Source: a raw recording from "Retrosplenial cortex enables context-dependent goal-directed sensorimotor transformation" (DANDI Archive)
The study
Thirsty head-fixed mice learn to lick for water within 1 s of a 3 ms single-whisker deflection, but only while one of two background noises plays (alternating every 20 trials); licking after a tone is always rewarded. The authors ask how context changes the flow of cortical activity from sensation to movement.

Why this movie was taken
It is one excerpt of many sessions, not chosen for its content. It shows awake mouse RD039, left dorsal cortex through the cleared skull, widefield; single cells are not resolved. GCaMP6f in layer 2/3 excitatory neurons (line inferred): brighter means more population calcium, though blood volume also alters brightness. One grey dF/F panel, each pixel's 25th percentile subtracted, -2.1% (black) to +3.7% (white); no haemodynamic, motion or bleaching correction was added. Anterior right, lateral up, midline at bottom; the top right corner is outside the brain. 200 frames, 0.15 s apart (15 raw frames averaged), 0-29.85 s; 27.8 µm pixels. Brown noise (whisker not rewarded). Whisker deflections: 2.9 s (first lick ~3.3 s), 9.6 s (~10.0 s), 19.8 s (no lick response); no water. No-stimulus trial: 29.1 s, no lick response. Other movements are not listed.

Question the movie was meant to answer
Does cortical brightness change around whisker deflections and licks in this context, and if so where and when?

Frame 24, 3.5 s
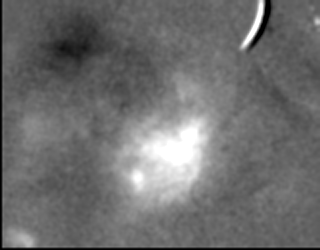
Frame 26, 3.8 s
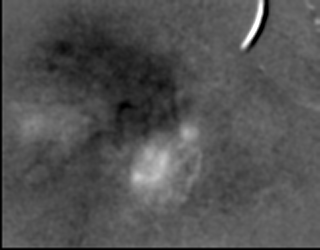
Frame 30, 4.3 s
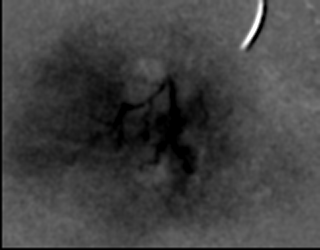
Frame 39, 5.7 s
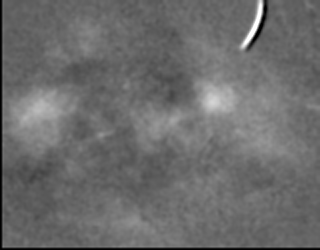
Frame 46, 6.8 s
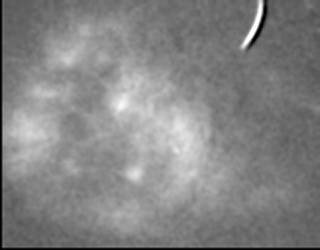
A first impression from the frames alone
Both lick trials saturate medial sensorimotor cortex while frontal cortex stays dim, although frontal cortex fires strongly in spontaneous bursts. Seen: at 3.3-3.5 s and 9.9-10.4 s the medial territory saturates at or just before the first lick, while the frontal and orofacial motor strip stays near baseline. The same strip lights up strongly without any listed lick at 13.5, 17.3-18.1 and 27.2 s, so the indicator reports well there. Established: licking is expected to recruit anterolateral and orofacial motor areas. Inference: the dominant layer 2/3 event in these unrewarded licks may be limb or body movement accompanying the lick. Alternatively, lick-related firing may be mainly in deeper layers that this signal does not sample, or frontal drive may be weak in the unrewarded context.

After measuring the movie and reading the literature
Licking brightens likely paw cortex over tongue cortex
On both unrewarded licks of one mouse, brightness rose most where the front paw is probably represented and little in frontal tongue areas, but the same mouse did this on rewarded licks too and two other mice did not once each area's usual variability was allowed for, so it is probably one animal's movement pattern, not an effect of missing reward.

The key missing tests come first: there is no paw video, blood correction or deep-layer recording, and only two unrewarded licks, so cause cannot be settled.

What is seen is simple. Twice this mouse licked after a whisker touch that would not be rewarded. Both times a compact patch brightened at or just before the first lick, centred 53% across and 63% down. The Methods' offset from whisker cortex predicts forepaw cortex at 52.9, 63.6%, an estimate not mapped in this animal. The patch rose 2.81 and 2.39%; tongue/jaw and anterolateral motor cortex rose 0.59 and 0.74%, close to the 0.56% on a no-lick whisker trial. Moving the frontal discs or removing the global mean leaves the contrast. But tongue/jaw sensory cortex rose 2.04% in the first trial, so the orofacial strip was not uniformly dim, and frontal cortex was not silent. The bursts showing that frontal cortex can respond also include forepaw rises, two of them about as large.

How far does it extend? The raw forepaw excess appears in all 8 calcium licks, but also in both GFP licks, and the forepaw site is about twice as variable as frontal cortex in every movie, GFP included. After scaling for that, the imbalance holds in 5 of 5 licks of this mouse and 0 of 3 in two others. It is therefore a claim about one mouse. In that mouse rewarded licks have equal or lower frontal-to-forepaw ratios (0.24, 0.18, 0.02 against 0.21, 0.31), which argues against missing reward as the cause, although frontal cortex had already ramped up there. Other mice with the same inferred layer 2/3 marker show clear frontal rises, which argues against a general deep-layer explanation.

Could processing have produced it? Averaging to 0.15 s can blur a brief frontal event; clipping would only understate the patch; the 25th-percentile baseline cancels when pre-stimulus values are subtracted; an excerpt of two licks may be unrepresentative. Uncorrected blood and head movement contribute: edges jump with the licks and vessels darken early in trial 1. GFP lick rises at the site are small, in one mouse.

I think a paw or postural movement with the lick is the likeliest cause, about 50%, and untested. Against it, equally low ratios occur at forepaw rises without listed licks in this clip; these might be unlisted movements.

The paper concentrates on the first 120 ms. PMC8285666, the nearest paper opened, already reports limb areas joining the pre-lick rise. What remains new is a single-mouse imbalance, of low interest until many licks are averaged with paw tracking.

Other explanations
1) Weak frontal drive because the whisker is unrewarded, about 5%. Against: same mouse, rewarded, ratios 0.24, 0.18, 0.02 v 0.21, 0.31 here. Caveat: frontal cortex had ramped before those stimuli (absolute peaks 1.7-2.7%), context and session differ, n=2 v 3. 2) Lick firing mainly in deeper layers, about 10%. Against as a general rule: two mice with the same inferred marker show frontal rises of +1.91, +1.79, +0.80%. Untestable in RD039. 3) Site-specific gain, blood or movement artefact makes much of the medial excess, about 20%. For: SD ratio about 1.9 in GFP as in calcium; edge jumps; early vessel darkening in trial 1. Against: GFP lick rises small; compact patch; onset before clear vessel darkening in trial 2. Only one GFP mouse, rewarded. 4) Brief frontal or orofacial event blurred by 0.15 s averaging or hidden by earlier ramping, about 15% as main cause; trial 1 has tjS1 rising before the lick. 5) Frontal bursts are unlisted licks, chewing or whisking: plausible, untested, can coexist with the others.

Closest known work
Nearest: PMC8285666 (opened, passages): whisker-to-delayed-lick widefield; in hit trials orofacial suppression, then a widespread pre-response rise in whisker and tongue/jaw motor areas, PPC and limb/trunk areas. Same: limb and orofacial cortex rise before licking. Different: trial averages, delayed task. Left as new: only the large limb-over-frontal imbalance on single licks of one mouse. PMC7332290 (opened, passages): home-cage lick task; video-correlation maps show a network around limb and facial cortices into frontal motor areas; licking bouts go with large ALM signals. Same: licking goes with limb networks. Different: ALM is prominent there. PMC6859494 (opened, passages): tjM1 neurons encode lick direction. PMC9991922 (opened, passages): movement responses exceed stimulus responses; frontal choice tuning differs by cell type and depth. PMC10255067 (abstract only): ALM cells in spontaneous licking and forelimb movement. PMC13313688 (opened): source.

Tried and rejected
Baseline masking: pre-stimulus subtraction leaves +0.59/+0.74%. Disc placement: 9 shifts all give ratios of 0.34 or less; global subtraction does not remove the contrast. Unrewarded-context effect: not needed, same imbalance on rewarded licks. Patch is tongue/jaw cortex: rejected on the supplied positions. Clipping as the whole story: slight; it would only lower the forepaw values. My own stronger claim that raw forepaw excess in every lick shows repetition: withdrawn, because GFP shows it too and SD scaling removes it in two mice. Lick-specificity of the low ratio: failed in this clip. Automatic peak localisation failed in other movies where edges or midline outshone cortex, so discs were used. Motion-proxy correlations were mixed and are not used as proof. Nine searches found no direct report of the ratio; matching is at abstract level, so absence in print is weak.

